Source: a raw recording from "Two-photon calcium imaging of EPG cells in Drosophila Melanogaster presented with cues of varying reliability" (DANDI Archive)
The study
The authors image EPG (head-direction, or compass) neurons in head-fixed Drosophila walking on an air-supported ball, with a bright vertical stripe and/or wind as direction cues, to ask how cue reliability shapes the head-direction signal and how cues are combined and learned. EPG axons tile the protocerebral bridge, a row of glomeruli; each half maps the full circle of directions.

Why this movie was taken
One of many recordings, not chosen for its content. Adult female, fly 40, 60D05/GCaMP7f (brighter when calcium rises). The stripe is the only cue, in closed loop (it moves with the fly's turns), after a block pairing stripe and wind. The bridge runs across the frame. Top: two-photon fluorescence, mean of 12 planes. Bottom: same view, rise above each pixel's 20th percentile in this clip; leftover brain movement also shows, and steady signal is removed. Covers 0 to 59.49 s, 183 frames, about 0.33 s apart, each averaging 3 volumes; the stretch with most turning of three random ones. Rigid in-plane motion correction, smoothing, fixed contrast; no bleaching correction stated. Rotated 90 degrees, possibly mirrored; scale not recorded. Ball heading was logged separately.

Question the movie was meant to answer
Where along the bridge is EPG calcium activity, and does it change over time or with the fly's heading?

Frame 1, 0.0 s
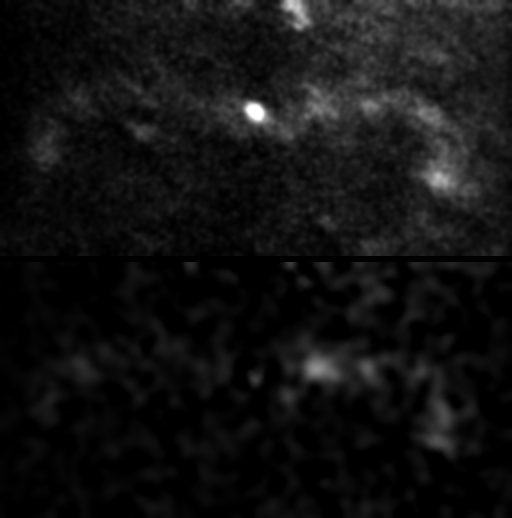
EPG neurons are the fly's compass cells. From other work, each has its dendrites in a wedge of the ellipsoid body and sends an axon to one bridge glomerulus. Local excitation and broad inhibition, relayed through partner neurons, hold activity in a single bump on that ring, which reaches the bridge as one bump in each half. Turning signals shift the bump and visual input from the stripe anchors it, so here the fly's own turns, with the matching stripe motion, should move calcium from glomerulus to glomerulus.

At the start, EPG axons in one half of the bridge carry most of the detectable calcium: GCaMP7f is raised most in glomeruli fairly near the midline, less in the next patch outward, and weakly at that half's lateral end. Because each half maps a circle, its medial and lateral ends represent neighbouring headings, so this could be one broad bump wrapping around, though one frame cannot show that. The other half shows only a faint lateral rise where a partner bump would be expected; weaker expression or a tilted bridge could explain this. The intense spot near the midline nearly vanishes once steady signal is removed, so it probably isn't reporting heading. Heading itself isn't shown.

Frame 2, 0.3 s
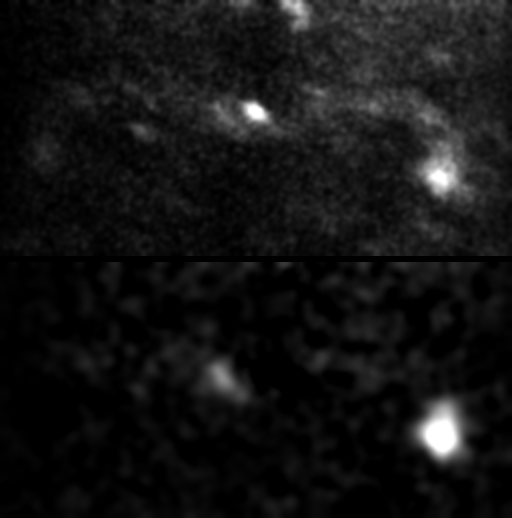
The EPG network has gathered its activity into a strong, compact bump, now shown by a pair of calcium peaks. GCaMP7f rises sharply in the lateral glomeruli of the previously brighter half and fades in that half's medial ones, while a weaker peak appears in the other half, just beside the midline. These two sites sit about one half-bridge apart, as expected for EPG neurons sharing a heading, so the second peak is probably the partner bump. This supports the earlier reading of activity wrapping around one half's ends, with weaker expression or a tilted bridge dimming the other half.

The change from medial to lateral is probably a jump by the shorter way around the ring, across the seam where the map's ends meet, rather than a sweep along the bridge. Even that route spans about three of eight glomeruli, a third of the circle or slightly more. The ball log, sampled every 1.5 s, gives only 31° of net turning over the first 1.5 s, so a matching turn is doubtful unless the fly swung out and back between samples. In other work bump amplitude rises with turning speed (PMC9729112), but glomeruli here also differ in brightness. One 0.33 s step cannot show the path.

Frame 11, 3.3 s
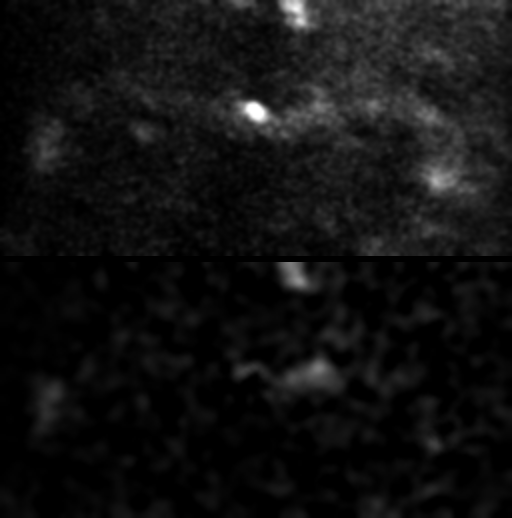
The EPG bump weakens, then moves back across the seam of the heading map. After staying strong until about 1.3 s, GCaMP7f fades in the lateral glomeruli of the brighter half and, more weakly, beside the midline in the other half. By about 2.3 s faint calcium sits on both sides of the midline and at both lateral ends, as if the bump straddled the seam. The old pair recovers at 2.6 to 2.9 s, so the change is not a smooth sweep.

By 3.3 s the complementary pair is active: medial glomeruli of the brighter half and the lateral end of the other. Each half has wrapped between its ends, roughly reversing the initial jump. The ball log changes by only 7° between 1.5 and 3.0 s, so a brief swing between samples or movement of the bump without a matching turn are both possible. The low amplitude need not mean slower movement or a less certain heading, because glomeruli beside the midline may simply signal less. Changes at the midline spot's rim and in the bright structure outside the bridge are probably residual brain motion.

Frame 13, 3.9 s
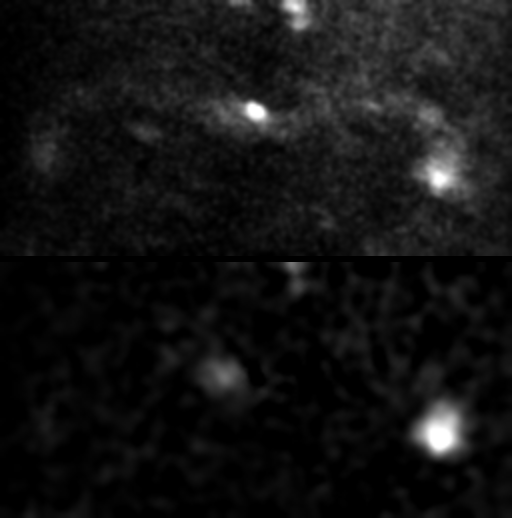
The EPG bump jumps back across the seam of the heading map and strengthens abruptly. At 3.6 s the weak pair still holds, in the brighter half's medial glomeruli and the other half's lateral end, so the network was still active at low amplitude rather than silent. By 3.9 s both sites have faded to near baseline, while GCaMP7f rises strongly in the brighter half's lateral glomeruli and moderately just across the midline in the other half.

This is essentially the pair from 0.3 s. Both halves switch within the same 0.33 s step, as expected if their EPG axons share one ring-wide bump, and brain motion would not easily produce such a paired exchange. No intermediate glomeruli light up, which favours a jump by the shorter way across the seam, still about a third of the circle, although a fast sweep could be missed. The ball log differs by only 1° between 3.0 and 4.5 s, so a lasting turn of that size did not drive the jump. A quick swing and return, or a shift of the bump without a turn, remain possible.

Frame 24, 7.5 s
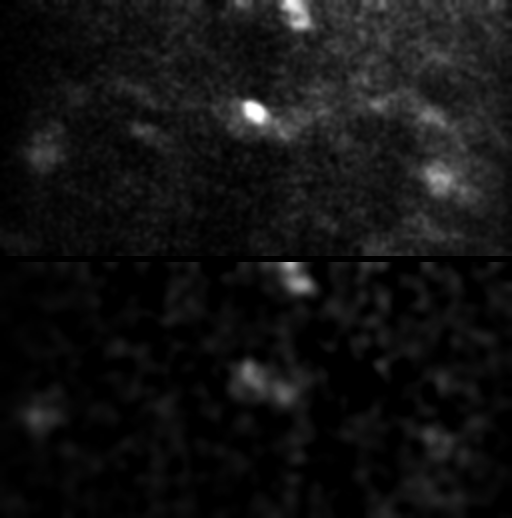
The EPG bump leans toward the seam of the heading map twice, returning the first time and staying there the second. GCaMP7f stays high in the brighter half's lateral glomeruli through 4.6 s, falls to less than half at 5.2 s, then recovers at the same place by 5.9 s. During that dip faint calcium appears at the other half's lateral end and just beside the midline in the brighter half, then fades as the lateral peak returns. So the bump probably shifted briefly onto the seam rather than losing drive in place.

After 6.2 s the lateral peak falls again, over about a second. By 7.5 s only faint calcium remains there, with weak rises in the other half's lateral end and on both sides of the midline. The ball log shows a negative turn of 32° between 6.0 and 7.5 s, and in this fly's wind recording negative turns carried the bump from lateral to medial glomeruli across the seam, so a real turn probably drove this step. The low amplitude may be partly positional, if glomeruli beside the midline signal weakly. Signal over the bright midline spot is less trustworthy, because brain motion may contribute there.

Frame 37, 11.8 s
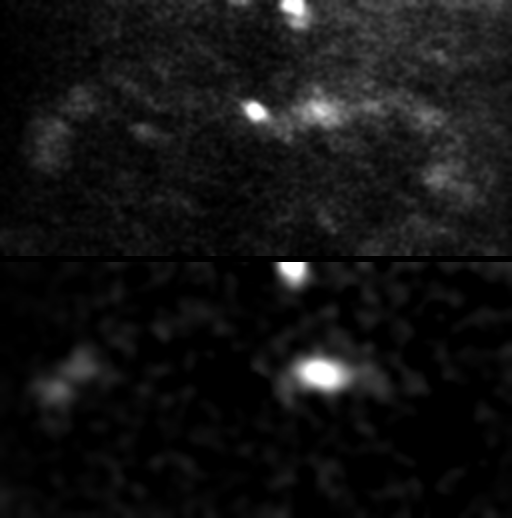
The EPG bump moves off the seam, drifts further around the ring while weak, then strengthens abruptly. From 7.5 to 8.8 s calcium stays low at the other half's lateral end and around the midline. Faint lateral flickers in the brighter half interrupt the drift at 9.2 and 10.8 s. By 9.8 to 10.5 s that half's weak GCaMP7f peak lies a little farther from the midline, and at 11.1 s it has almost faded.

By 11.8 s these medial glomeruli are strongly active, and the partner signal in the other half now extends from its lateral end into the next patch inward. Both peaks have therefore shifted the same way along the bridge, as expected if both halves read one ring-wide bump. The bump now sits about a third of the circle from its earlier lateral site.

The ball log does not explain the drift: the fly turned back by 36° between 7.5 and 12.0 s, a direction that carried the bump the opposite way in this fly's wind recording. The bump may have slipped relative to the ball heading. The heading changed by only 4° around the late surge, so its cause is open. The structure outside the bridge also brightens, so brain motion may contribute, but it would not readily explain the matched pair.

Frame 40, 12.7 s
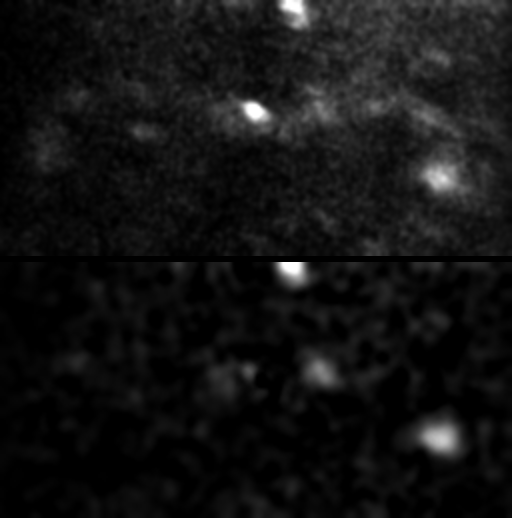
The EPG bump holds its heading for a few tenths of a second, weakens slightly, then jumps back across the seam of the map. Through 12.1 s, calcium stays high in the brighter half's medial glomeruli and spreads weakly into the next patch outward, while the other half's weak lateral signal also shifts slightly inward. This matched drift continues the earlier small rotation, and both peaks dim a little by 12.4 s.

Within the next step, GCaMP7f rises strongly in the brighter half's lateral glomeruli and faintly just across the midline, restoring roughly the pair from 3.9 s. The old medial peak lingers, probably through slow indicator decay or averaging over the switch, rather than two stable bumps. The glomeruli between show no clear rise, favouring the shorter way across the seam, although a faster sweep could be missed. The structure outside the bridge stays bright throughout, so brain motion is an unlikely cause. The jump still covers about a third of the circle, while the ball log changes by only 8° between 12.0 and 13.5 s, so a turn of matching size is unlikely unless the fly swung back within that time.

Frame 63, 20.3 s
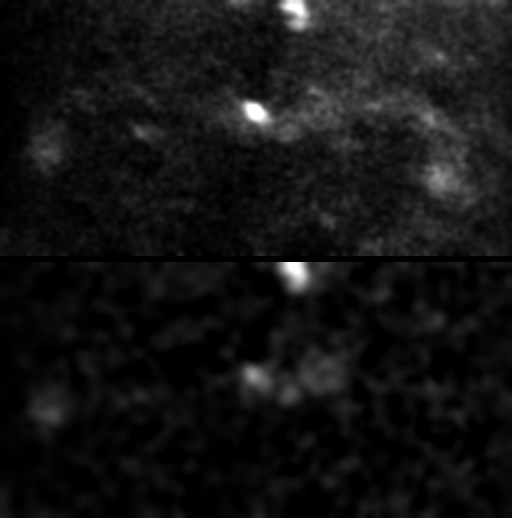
The EPG bump alternates repeatedly between its two main sites, about a third of the circle apart, then ends weak beside the seam. GCaMP7f in the brighter half's medial glomeruli peaks at 13.7, 15.7, 17.0 and 19.6 s, with weak partner signal at the other half's lateral end and next patch inward. Between these peaks the brighter half's lateral glomeruli take over at 14.7, 16.3 and 18.3 s, with a weaker partner just across the midline. The exchanges come about every 0.8 s and involve both halves. The structure outside the bridge is dim through several of them, so brain motion is an unlikely cause.

At 19.0 s both ends of the brighter half are active together, which fits a passage between sites. By 20.3 s only weak medial and opposite-lateral signals remain; the midline spot is less reliable, as the outside structure brightens again.

The ball log stays between -12° and -6° from 13.5 to 18.0 s although both sites are active, so these exchanges do not follow lasting turns, though quick swings between samples could be missed. The 31° negative turn by 19.5 s does match the departure from the lateral site toward the seam.

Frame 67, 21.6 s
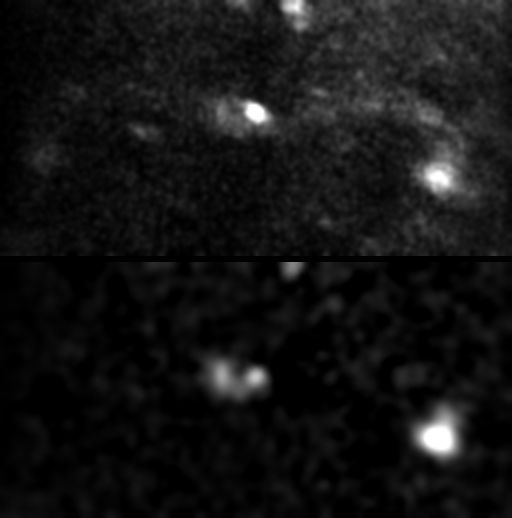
The EPG bump steps back across the seam of the heading map while weak, then regains strength over about two-thirds of a second. From 20.3 to 20.9 s, GCaMP7f fades in the brighter half's medial glomeruli and dims more slowly at the other half's lateral end. At 20.9 s, a faint rise at the brighter half's lateral end overlaps with these remnants, as if one weak bump straddled the seam.

By 21.2 s the brighter half's lateral glomeruli are strongly active, and by 21.6 s they are stronger still, with a clear partner peak beside the midline in the other half. The partner looks later, but its dimmer signal may simply take longer to emerge from the background.

The ball log shows a positive turn of 27° between 19.5 and 21.0 s, the direction that carried the bump from medial to lateral across the seam in this fly's wind recording. A real turn therefore probably brought the bump back. Its growth may reflect stronger drive or simply arrival in brighter glomeruli. The structure outside the bridge dims at 21.2 s, so brain motion may alter amplitude, but it would not readily produce the paired exchange.

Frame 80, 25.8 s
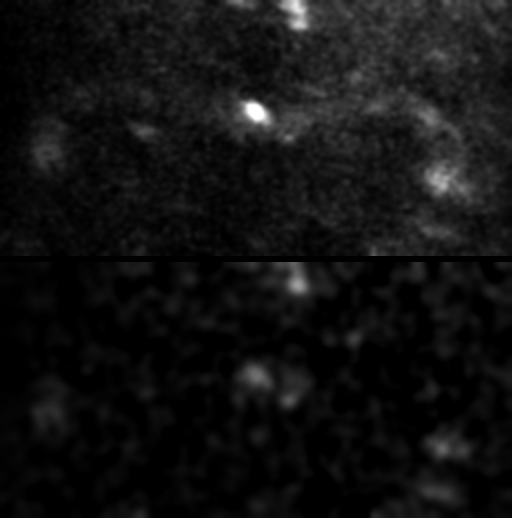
The EPG bump keeps returning to one heading for about 3.5 s, with two excursions toward the seam, then loses amplitude and spreads across it. At 22.2 s GCaMP7f drops by about half in the brighter half's lateral glomeruli while faint calcium appears in that half's medial glomeruli and the other half's lateral end. By 22.9 s the original pair is strong again.

A deeper excursion follows: at 23.9 to 24.2 s the lateral peak falls to less than a quarter, and weak signal lies at the other half's lateral end and beside the midline. It returns within one step at 24.5 s. In both dips the seam sites rise as the main pair falls, so one bump probably shifted and came back. The ball log shows a 17° negative turn by 24.0 s, in the direction expected for the second excursion.

The lateral peak stays strong from 24.5 to 25.2 s, then collapses by 25.8 s, leaving weak signal at both lateral ends and both sides of the midline. The logged heading shifts only slightly further between 24.0 and 25.5 s, so the turn behind this is less clear. Structures outside the bridge brighten at the same time, so brain motion may exaggerate the drop.

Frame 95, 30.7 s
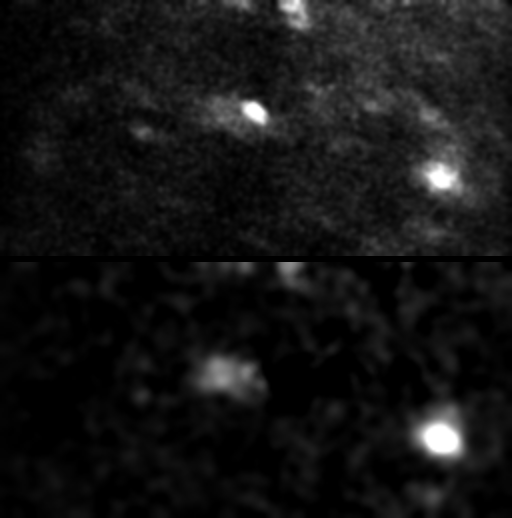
The EPG bump recovers at its old heading, crosses the seam of the heading map at low amplitude, then returns abruptly and strongly. By 26.8 s the brighter half's lateral glomeruli are strongly active again, with a weak partner across the midline, so the collapse at 25.8 s was brief. By 27.5 s that peak has nearly gone, and calcium then builds slowly in the brighter half's medial glomeruli, peaking modestly at 29.1 s alongside weak signal at the other half's lateral end. This pair is fading at 30.1 s.

At 30.4 s the lateral glomeruli take over within one step, and by 30.7 s GCaMP7f is intense there, with the partner in the other half unusually clear beyond the midline spot, so this signal isn't just motion at the spot's rim. The medial glomeruli fall silent as the lateral ones surge, as expected if broad inhibition permits only one bump. The ball log shows a slow negative drift of 9° from 25.5 to 28.5 s, then a positive turn of 23° by 30.0 s. Both have the direction expected for these moves, so turning probably drove them, although the bump moved farther around the ring than the fly turned.

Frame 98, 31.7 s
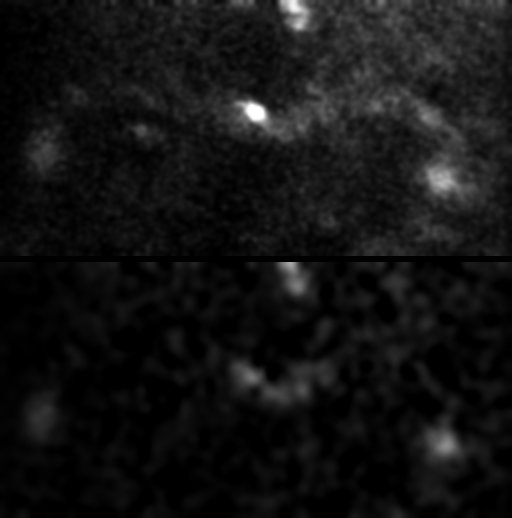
The EPG bump slides gradually across the seam of the heading map while losing amplitude. GCaMP7f stays intense in the brighter half's lateral glomeruli at 31.1 s, then falls by 31.4 s and is weak by 31.7 s, and its partner just across the midline fades alongside it. As they fade, calcium rises in the brighter half's medial glomeruli, faintly from 31.1 s, and the other half's lateral end joins by 31.4 s.

By 31.7 s all four sites are weakly active, as expected if one bump straddles the seam and both halves read it. The glomeruli in between show no matching wave, so this is probably a step the shorter way around the ring. Part of the leftover lateral signal may be slow indicator decay. The ball log gives a negative turn of 23° between 30.0 and 31.5 s, the direction expected for leaving the lateral site, so a real turn probably drove it. The drop in amplitude need not mean weaker drive, since glomeruli beside the midline may simply signal less. Signal on the midline spot itself may be brain motion, but the opposite lateral rise is harder to explain that way.

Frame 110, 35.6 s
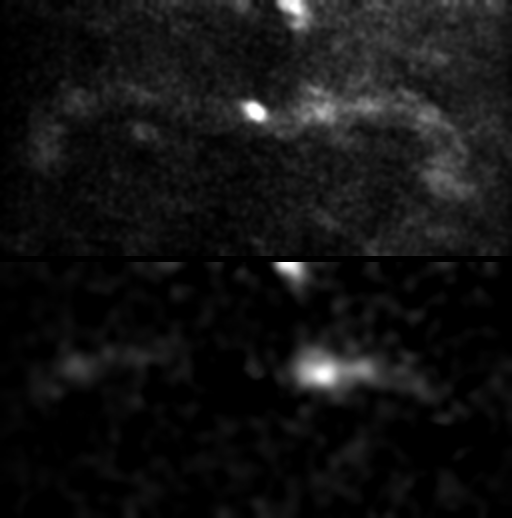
The EPG bump lingers at the seam, flares once at its old heading, then crosses over and moves further around the ring as it strengthens. From 31.7 to 33.0 s it stays weak and straddles the seam. At 33.3 to 33.7 s GCaMP7f rises strongly in the brighter half's lateral glomeruli, with a partner near the midline. By 34.3 s the medial glomeruli and the opposite lateral end are sharing the activity, and by 35.0 s the old pair has nearly gone.

By 35.6 s the medial peak is intense, with a tail into the next glomeruli outward, while the other half's weak signal has left its lateral end for the patch inward and tails toward the midline. Both halves shift the same way along the bridge, resembling the displacement at 11.8 s, with more spread. The tails may reflect a broader bump or movement within the averaging window. The ball log fits the flare (a 20° positive turn by 33.0 s) and the return to the seam (18° negative by 34.5 s). It does not fit the last move, because by 36.0 s the fly had turned back 16° the other way. The outside structure brightens too, but brain motion would not readily produce these matched shifts.

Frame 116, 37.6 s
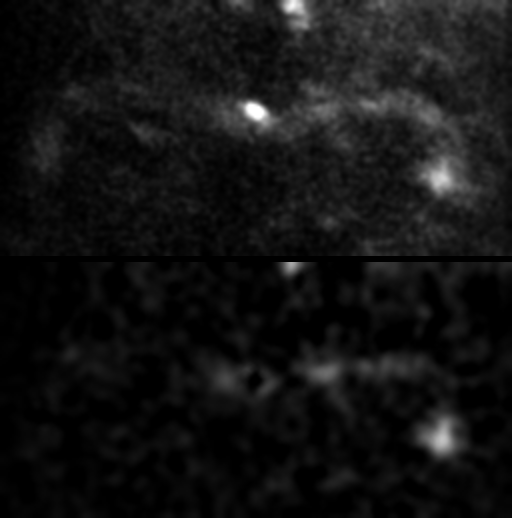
The EPG bump holds its displaced heading for about 1.7 s while losing amplitude unevenly, then jumps to the old heading within one 0.33 s step. GCaMP7f remains highest in the brighter half's medial glomeruli through 37.3 s, dipping at 36.3 s and partly recovering at 36.6 s. A weaker tail reaches outward along that half, with matching inward spread in the other half. The peak stays put, so this looks more like a broadened bump than a sustained rotation.

By 37.6 s the brighter half's lateral glomeruli are strongly active, with a faint partner just across the midline beyond the bright spot. Weak medial and intermediate calcium remains, probably from slow indicator decay or averaging over the switch. A jump across the seam is likely, though the tail leaves a fast sweep of the bump the long way possible. In either case the fly itself made no such turn: the ball log changes by only 8° between 36.0 and 37.5 s, and its running total excludes a lasting turn the long way. The outside structure dims too, so brain motion may affect amplitudes.

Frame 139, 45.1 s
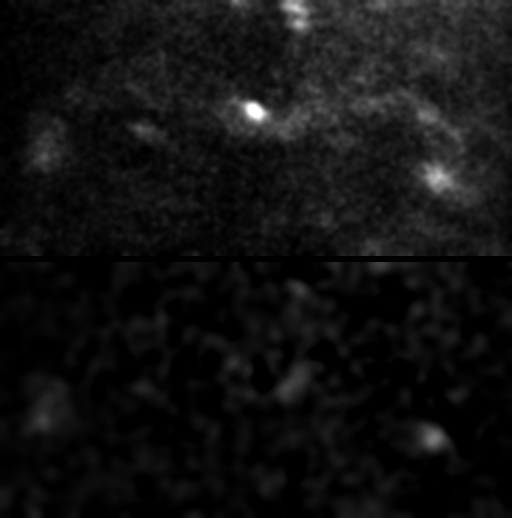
The EPG bump peaks at its old heading, crosses the seam of the heading map, flares there once more, then settles into a weak state beside the seam. The lateral peak reached at 37.6 s grows to full strength at 37.9 s, with a clear partner across the midline, and fades by 38.9 s, when all the sites around the seam are faintly active. By 40.2 s GCaMP7f is moderately raised in the brighter half's medial glomeruli, with a weak partner at the other half's lateral end. At 41.2 s the pair has exchanged: the lateral glomeruli are strongly active, with a partner just across the midline. The structure outside the bridge is bright at both times, so brain motion is an unlikely cause of the swap.

By 42.5 s that peak is gone, leaving faint opposite-lateral signal. At 43.8 s the weak signal beside the midline lies closer to it than at 40.2 s, so the bump is probably nearer the seam. By 45.1 s the brighter half's lateral end rejoins moderately while the other sites persist, fitting one straddling bump.

The ball log turns negative by 22° as the first peak fades and by 33° between 40.5 and 43.5 s, the direction expected for leaving the lateral site. The long stay at the seam therefore probably reflects a real heading.

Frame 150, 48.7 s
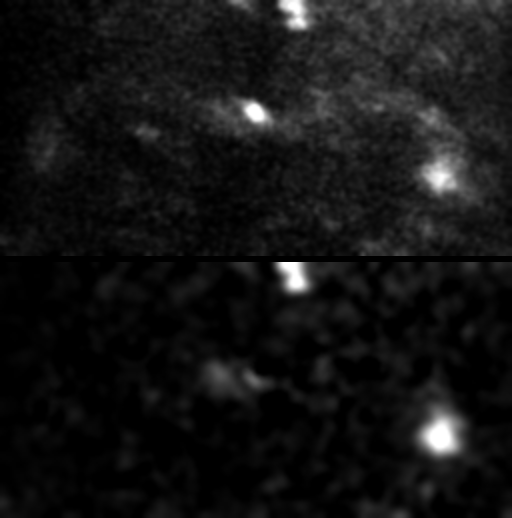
The EPG bump slips off the seam of the heading map, drifts slowly further around the ring, then returns strongly to its old heading. By 45.8 s the brighter half's lateral end has faded, leaving weak calcium beside the midline and at the other half's lateral end. Over the next 1.3 s the brighter half's medial peak moves outward along the bridge and strengthens modestly. The dim partner shows no clear matching shift, so this drift rests mainly on one half.

At 48.0 s GCaMP7f rises in the lateral glomeruli while the medial peak dims where it was, without first sliding back toward the midline. By 48.7 s the lateral glomeruli are intense, their partner lies just across the midline, and the displaced pair has almost gone. That favours a jump across the seam, or a move too quick to resolve. The ball log shows the same heading at 45.0 and 46.5 s, so the slow drift has no matching net turn. A 10° positive turn by 48.0 s has the right direction for the return but is much smaller than the bump's jump. The outside structure brightens too, so brain motion may inflate the final amplitude, but not readily cause the exchange.

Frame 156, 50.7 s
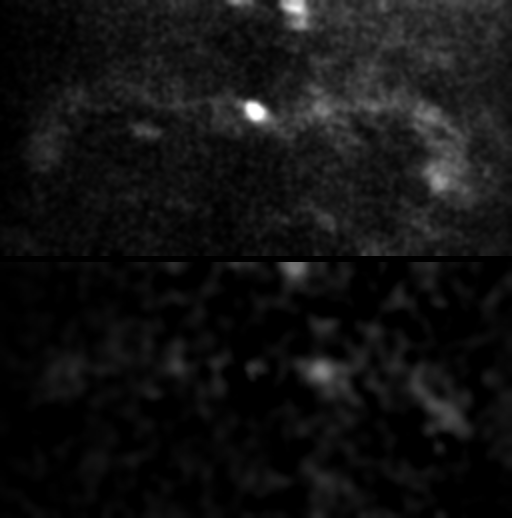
The EPG bump loses amplitude and spreads back over the seam of the heading map within about a second, then ends weak and centred on the displaced medial site. GCaMP7f in the brighter half's lateral glomeruli declines from 48.7 to 49.4 s and is faint by 49.7 s, while its partner across the midline fades first. Medial glomeruli brighten from near the midline at 49.4 s, then settle slightly outward.

From 50.0 to 50.3 s, moderate lateral activity returns alongside the medial peak, fitting one weak bump straddling the seam. By 50.7 s the medial peak stands nearly alone, with only a very faint rise toward the other half's lateral side.

The lateral remnant now lies in glomeruli slightly inward. A rotating bump should not move inward there while also occupying the medial site, so this is probably broadening or brain motion; the outside structure dims sharply from 50.3 s. The ball log turns slowly the other way, by 13° between 48.0 and 51.0 s, which should favour the lateral site. So the departure has no matching net turn, and the bump probably broadened or slipped relative to the fly's heading, unless a quick swing fell between samples.

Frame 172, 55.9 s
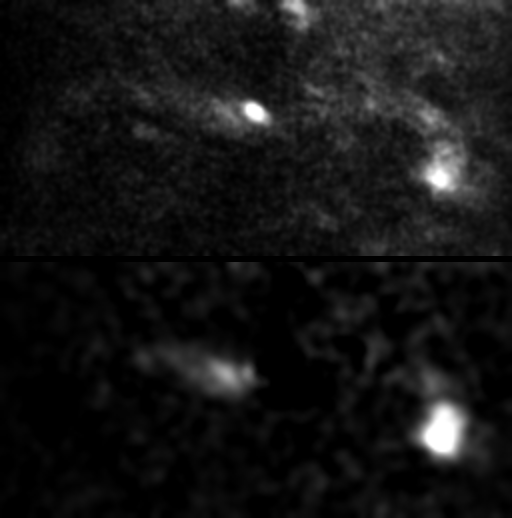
The EPG bump returns briefly to its old heading, moves to the displaced medial site and broadens outward from it, then concentrates strongly at the old heading again. At 51.0 to 51.3 s GCaMP7f is strong in the brighter half's lateral glomeruli, with a partner across the midline, while the medial peak nearly vanishes. By 52.0 s the medial peak is back and the lateral one is fading. From 52.6 s a tail reaches outward from the medial peak, while faint signal extends inward from the other half's lateral end. By 54.9 s weak calcium spans most of the brighter half's arc, and the other half's signal reaches mid-bridge. At 55.2 s the stronger activity lies toward the lateral end.

At 55.9 s the lateral glomeruli are intense, with a clear partner across the midline. Intermediate glomeruli were active beforehand in both halves, and the partner's tail points outward, so the activity may have travelled the long way around the ring. The fly did not: the ball log changes by only 21° between 52.5 and 55.5 s, and in the opposite direction to that travel. A poorly focused bump that then refocused is therefore at least as likely. Brain motion may exaggerate the spread at 54.9 s, when the outside structure is bright, but the spread began while it was dim.

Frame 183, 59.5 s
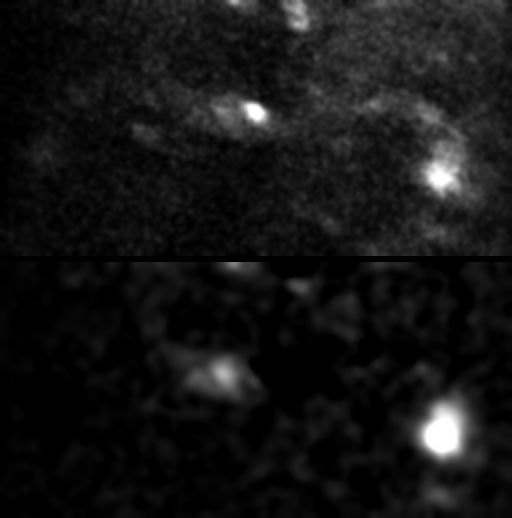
The EPG bump holds its old heading for the last 3.6 s, apart from two brief leans toward the seam of the heading map. At 56.5 s and again at 58.8 s, GCaMP7f drops in the brighter half's lateral glomeruli, more at the second dip, while faint calcium appears just beside the midline in that half and at the other half's lateral end. In between, and again by 59.5 s, the lateral peak is strong with its partner just across the midline. The seam sites rise as the main pair falls, so one bump probably leaned over the seam and slipped back. The ball log varies by only 8° across its samples at 55.5, 57.0 and 58.5 s, which fits the held position; the leans are too brief for it to resolve.

The partner's outward tail from 55.9 s has mostly gone by 56.5 s, which fits calcium left behind by a sweep but also a broad bump refocusing. Across the clip this lateral site tends to be brightest and the glomeruli beside the midline dim, in this fly's wind recording too, so part of the amplitude change between sites probably reflects uneven expression or focus rather than drive.

